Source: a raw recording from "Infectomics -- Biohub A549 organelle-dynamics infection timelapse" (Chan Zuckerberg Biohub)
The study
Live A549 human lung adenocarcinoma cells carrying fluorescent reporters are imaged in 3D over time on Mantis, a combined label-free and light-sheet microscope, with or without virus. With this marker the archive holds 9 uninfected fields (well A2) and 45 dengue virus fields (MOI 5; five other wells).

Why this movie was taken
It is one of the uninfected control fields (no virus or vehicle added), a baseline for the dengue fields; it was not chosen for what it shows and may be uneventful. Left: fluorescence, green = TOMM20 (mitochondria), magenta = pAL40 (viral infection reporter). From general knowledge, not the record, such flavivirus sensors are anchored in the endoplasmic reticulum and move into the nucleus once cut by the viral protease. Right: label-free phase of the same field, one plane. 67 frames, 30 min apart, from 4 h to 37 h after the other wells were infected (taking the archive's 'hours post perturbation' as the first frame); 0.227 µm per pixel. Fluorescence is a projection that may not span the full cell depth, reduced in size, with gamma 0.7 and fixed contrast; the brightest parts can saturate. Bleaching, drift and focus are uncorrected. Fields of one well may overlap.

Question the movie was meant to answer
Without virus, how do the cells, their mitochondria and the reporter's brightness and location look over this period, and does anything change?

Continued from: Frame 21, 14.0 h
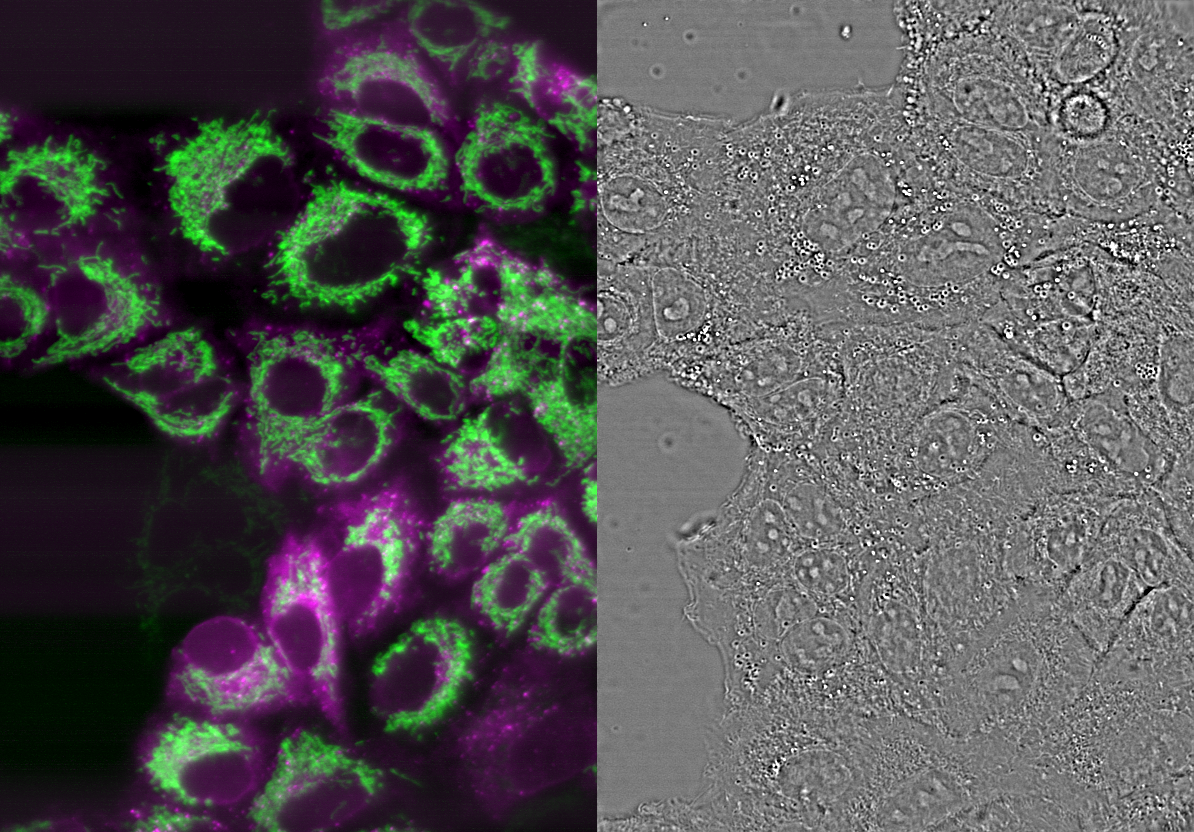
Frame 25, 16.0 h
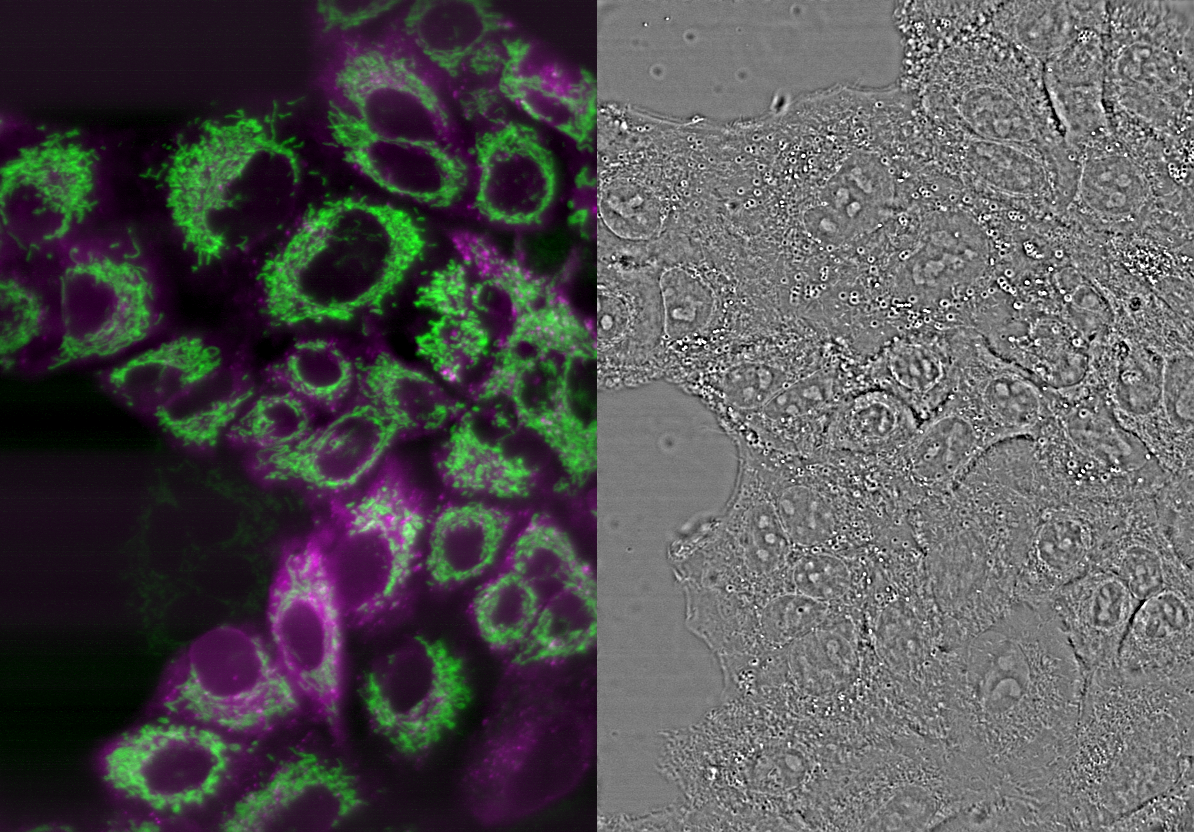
The pause in division ends: a cell inside the sheet completes the eighth clearly seen mitosis. It is flat with a mitochondria-ringed nucleus at 14.0 h, a refractile sphere at 14.5 h and two compact daughters by 15.0 h, so rounding through cleavage takes no more than about an hour. Its mitochondria remain short threads at 14.5 h and already ring both daughter nuclei at 15.0 h. The daughters are still raised at 16.0 h, probably because crowding neighbours slow their respreading.

The small sphere near the upper edge flattens by 15.0 h, leaving narrow cells along a raised border. That favours respreading after division over death or extrusion, though cleavage was not seen.

At the lower free edge, the sheet advances into open substrate. A cell there moves outward while its mitochondrial crescent becomes a ring, consistent with coordinated migration and organelle repositioning.

pAL40 stays in its baseline pattern, with no new nuclear accumulation.

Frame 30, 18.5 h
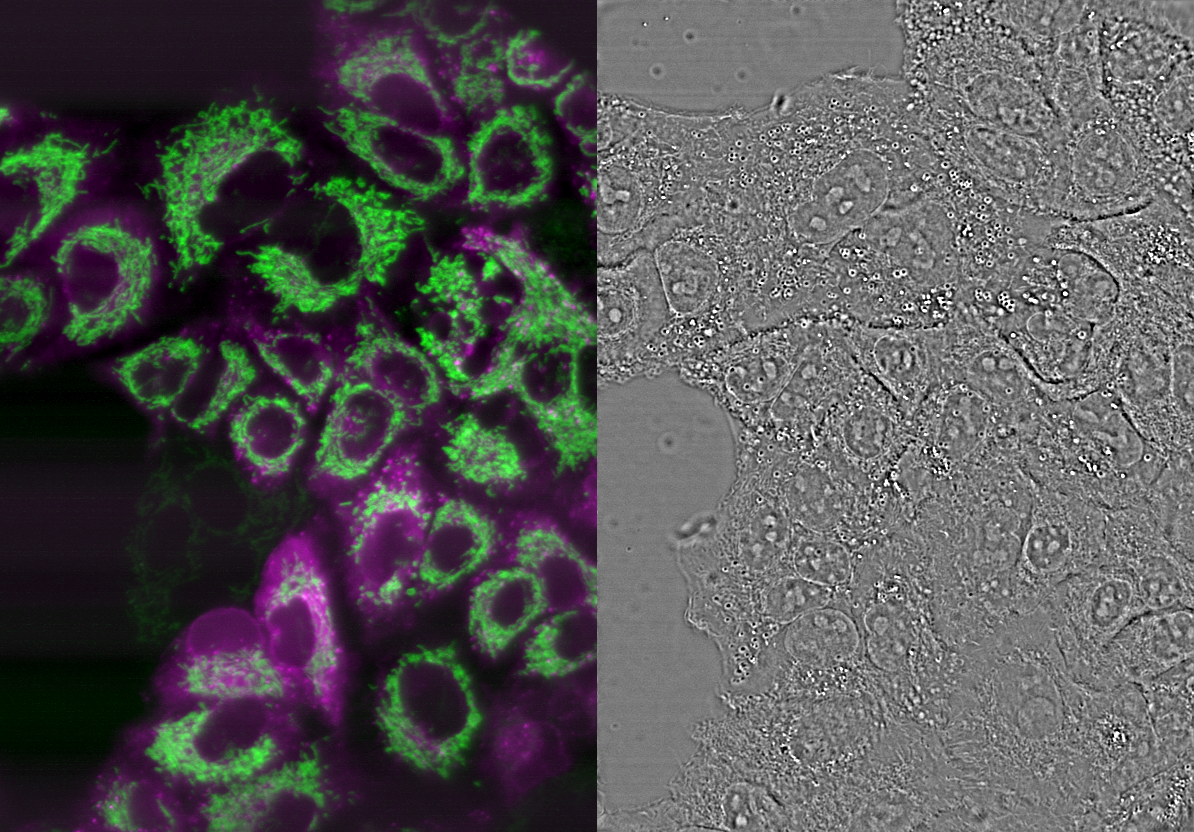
The uninfected sheet keeps cycling, with two more cells dividing, the ninth and tenth clearly seen. Near the upper right border, a cell becomes a refractile sphere by 17.0 h and splits into compact daughters by 17.5 h; they are respreading by 18.5 h, with mitochondria curving round a nuclear area. At the lower right edge, the large reporter-expressing, TOMM20-dim cell rounds up by 17.0 h, when pAL40 surrounds a dark central bar, probably the metaphase chromosomes. Two lobes appear by 17.5 h, and the daughters then flatten, partly out of view. The eighth division's daughters have also lost their raised outlines, so crowding delayed but did not prevent respreading.

The large cell above the centre opens its mitochondrial ring into a crescent, mainly between 17.5 and 18.5 h, while its nucleus shifts toward its neighbour's. Threads persist, favouring nuclear movement and microtubule transport over fragmentation.

pAL40 haze stays in the same strong expressers' nuclei, without clear new accumulation.

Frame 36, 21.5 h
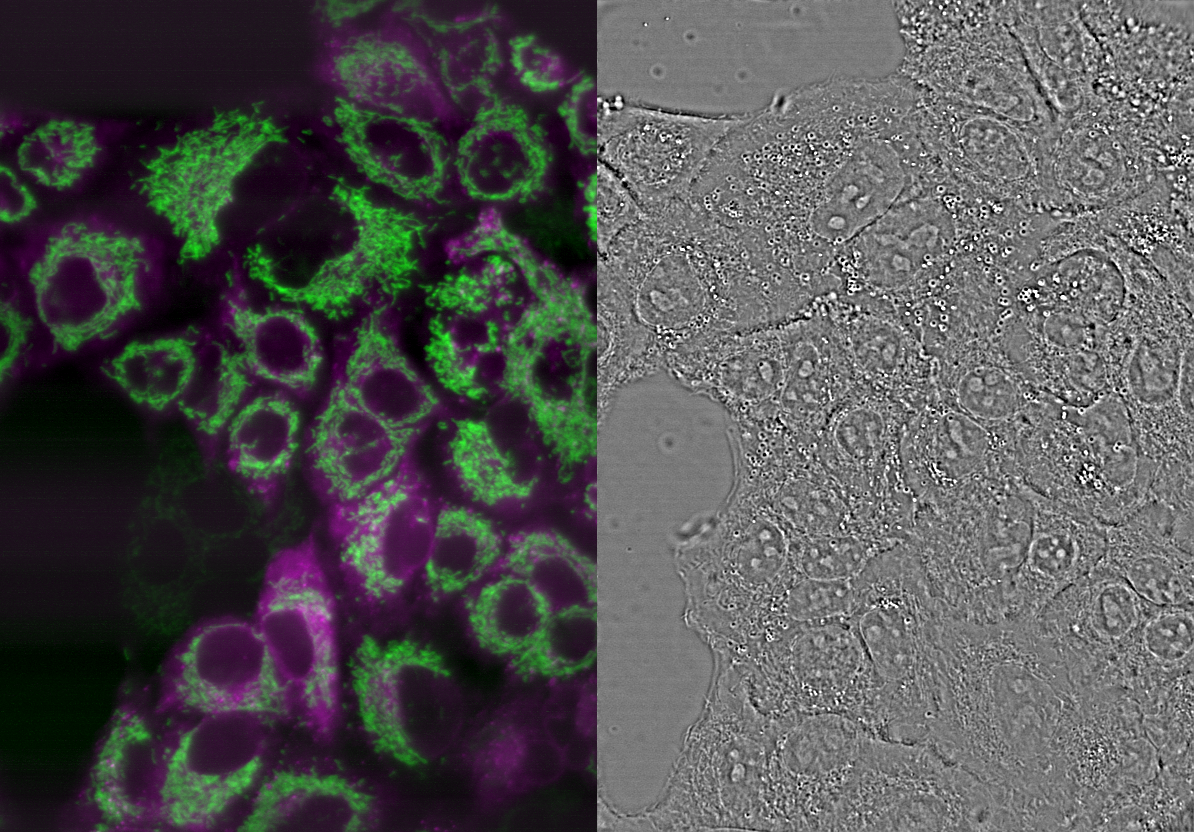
The sheet keeps cycling, with an eleventh division at its upper left edge. That cell is still flat at 20.5 h, a refractile sphere with compact mitochondria at 21.0 h, and two TOMM20-positive bodies by 21.5 h. One lies partly out of view, but the pace again fits rounding and cleavage within about an hour.

Interphase cells mostly rearrange their insides. In the large flat cell at the lower right, the mitochondrial ring opens by 19.5 h into a crescent that lasts to 21.5 h. In the lower-left cell of the bright pair, mitochondria lie below the nucleus at first and flank it by 21.5 h. Both keep threadlike networks, so these are probably nuclear shifts plus microtubule transport, not damage.

That bright cell dims by roughly a quarter over its nucleus from 20.0 to 21.5 h, and its cytoplasm dims about as much, so nuclear pAL40 stays near half the cytoplasmic level. The reporter is therefore not being redistributed; the whole cell fades, perhaps by spreading or bleaching. The multipolar progeny stay flat and TOMM20-dim, so the low expression is lasting.

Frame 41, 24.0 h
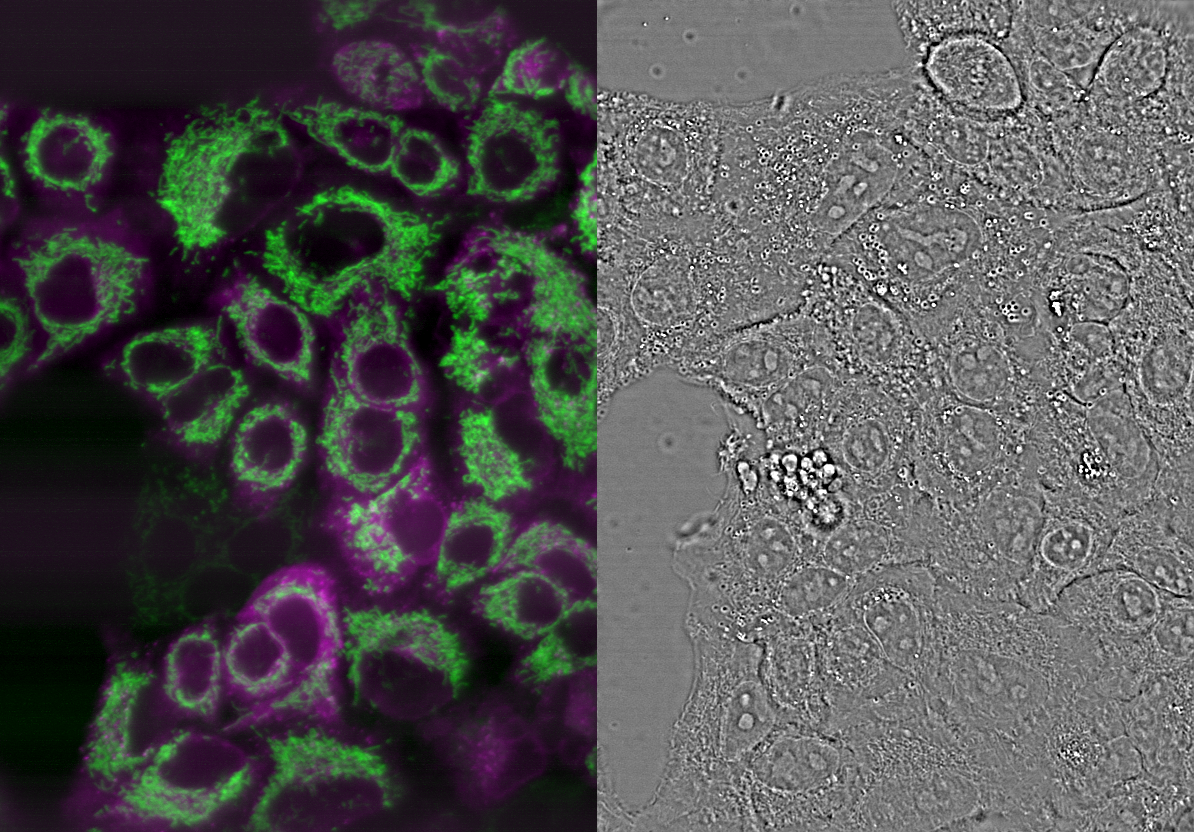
The uninfected sheet keeps proliferating, with a twelfth and thirteenth division. Below the upper free edge, a cell pulls in its margins at 22.0 h, is spherical at 22.5 h and is two cells by 23.0 h. The lower-left cell of the bright pair rounds up from 22.5 h and has cleaved by 23.5 h. All four daughters ring their nuclei with mitochondria by 24.0 h. A third cell, at the upper edge, is raised with mitochondria across its nuclear area, so it may be entering mitosis.

One of the four TOMM20-dim multipolar progeny probably dies, in an apoptosis-like way. At 23.5 h faint mitochondrial threads still surround four nuclear shadows; at 24.0 h the uppermost is covered by refractile blebs, its mitochondria have broken into clustered granules and its nucleus is lost to view, while the other three keep theirs. That one dies alone suggests it was a separate cell. Multipolar progeny are known to be less viable (PMC6422193), but no caspase signal confirms the route.

The large cell above the centre re-closes its mitochondrial crescent into a ring, mainly between 23.0 and 23.5 h. pAL40 shows no clear new accumulation in interphase nuclei.

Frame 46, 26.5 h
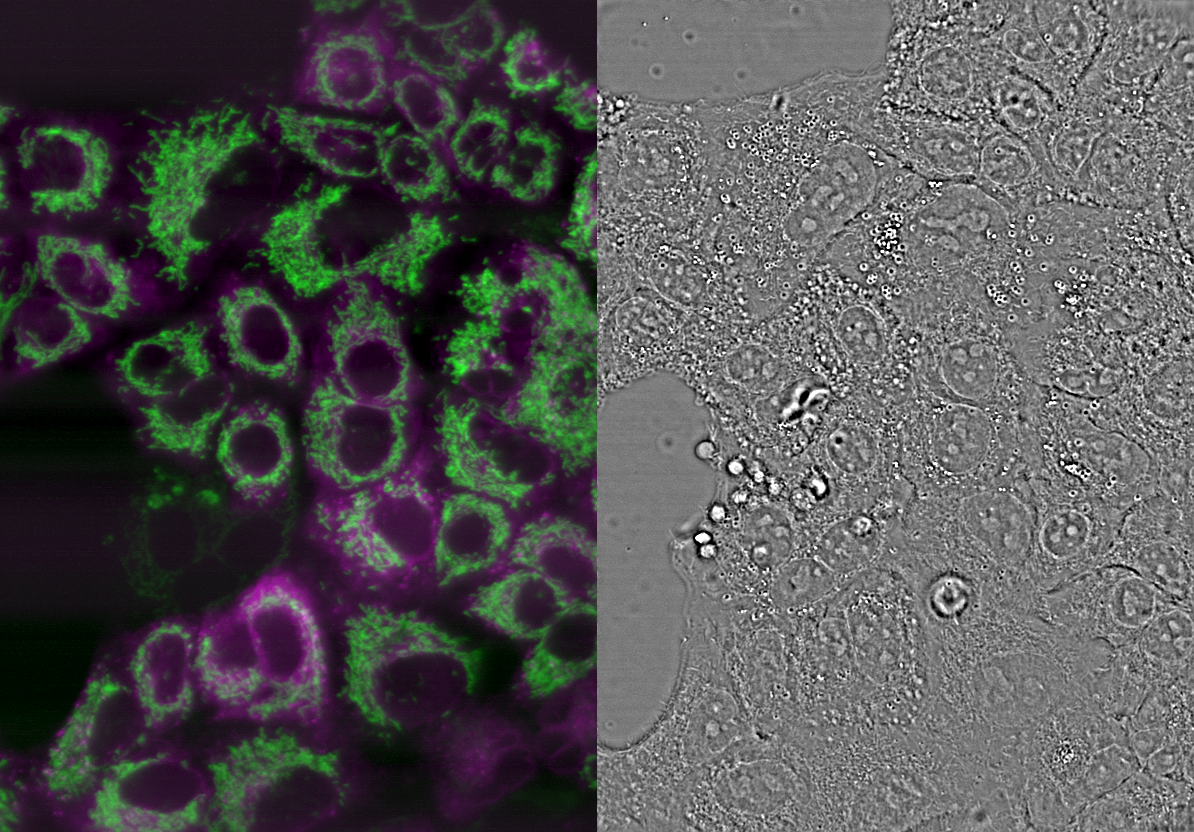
The uninfected sheet keeps cycling, with three more divisions (fourteenth to sixteenth). The raised upper-edge cell suspected of entering mitosis was indeed doing so, and is two cells by 24.5 h. A neighbour to its right rounds up at 24.5 h, blebs with compacted mitochondria at 25.0 h, probably around cytokinesis, and is two by 25.5 h. A cell near the left edge is raised at 25.0 h and divided by 25.5 h. All three daughter pairs ring their nuclei with mitochondria by 26.5 h.

The dead progeny cell's remains disperse. Its refractile cluster breaks into scattered beads, probably apoptotic bodies, some reaching the free edge. Three nuclei with threadlike mitochondria remain and no fourth emerges as the cluster thins. The granules of its TOMM20 signal gather into a few larger, brighter spots at the same place, so the fragments are probably condensing; surviving progeny or neighbours may be engulfing some.

The large cell above the centre reopens its mitochondrial ring as its nucleus shifts upward. pAL40 shows no clear new nuclear accumulation.

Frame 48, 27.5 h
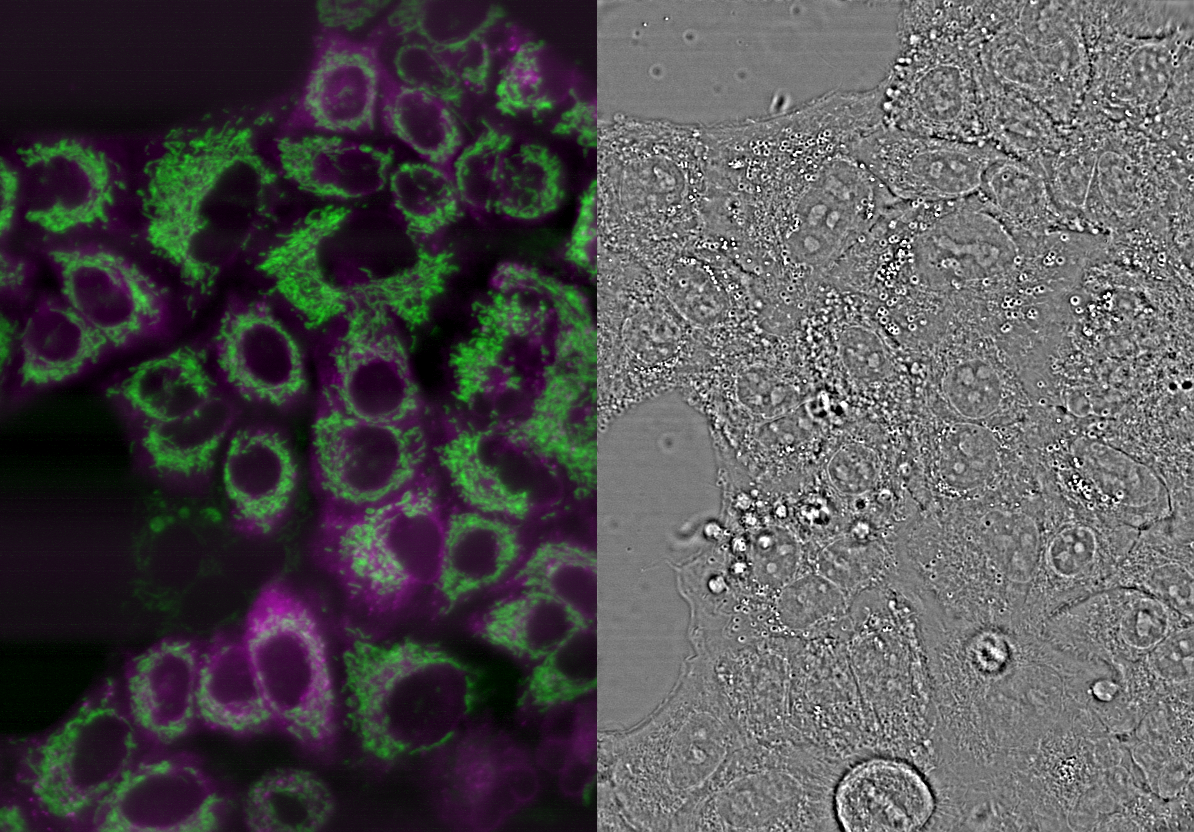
The sheet sends another cell into mitosis, the seventeenth seen, at its lower border. That cell is still flat at 27.0 h, its mitochondria fringing a nuclear area. By 27.5 h it is a refractile sphere with TOMM20-positive mitochondria packed around a darker centre, where phase shows a bar, probably chromosomes aligned at metaphase. Rounding within half an hour fits the earlier divisions; cleavage has not yet happened.

Interphase cells keep rearranging. In the large cell above the centre, two mitochondrial masses join more fully beneath the nucleus, forming a cup of intact threads. The upper-right bright expresser narrows and draws out a pAL40-rich tip, probably a change in shape that thickens its cytoplasm there.

Over the three surviving multipolar progeny, the beads and a few rounded TOMM20 spots persist, and the survivors keep their threads and nuclei, so damage is not visibly spreading. That fits slow clearance of one dead cell; whether the spots are outside or engulfed cannot be told. pAL40 shows no new nuclear accumulation.

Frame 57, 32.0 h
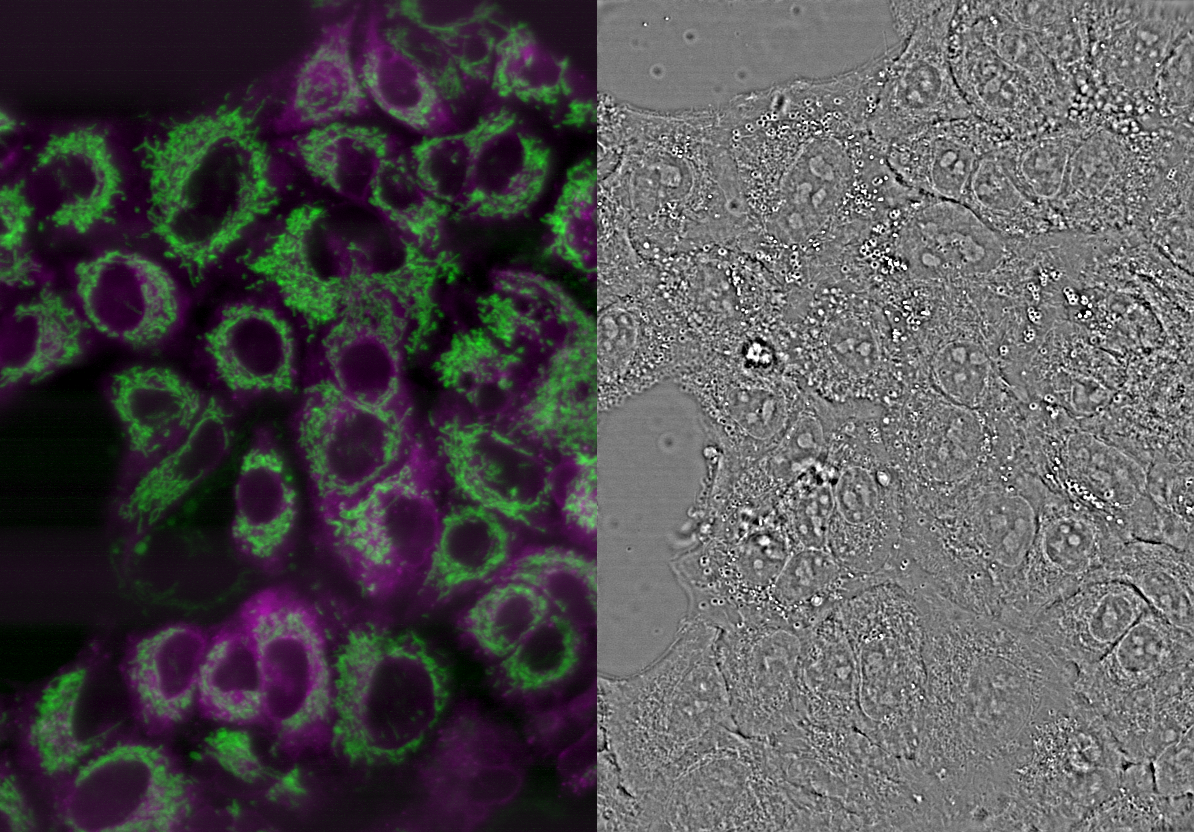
The sheet goes quieter. The lower-border cell completes its division: by 28.0 h the sphere has become a flat daughter with mitochondria ringing a nuclear area, and a second mitochondrial arc curves round a dark centre beside it, cut off by the border, so probably the other daughter. No other full division is clear, though a rounded cell at the right border at 30.5 h is no longer round by 31.0 h and may have divided too.

At the left gap, one of two adjoining cells stretches into a spindle, its threads aligned with its long axis, near the place the dead progeny cell had held. Cells below advance into the gap. The large upper-left cell closes its mitochondrial crescent into a ring, while the cell above the centre splits its cup into two flanking masses, again without losing threads.

The refractile beads gather by 29–30 h and are fewer by 32.0 h, consistent with clearance or detachment.

The narrowing bright cell at the upper edge shows more pAL40 haze over its nucleus, but TOMM20 threads cross there too, favouring overlying cytoplasm over cleavage.

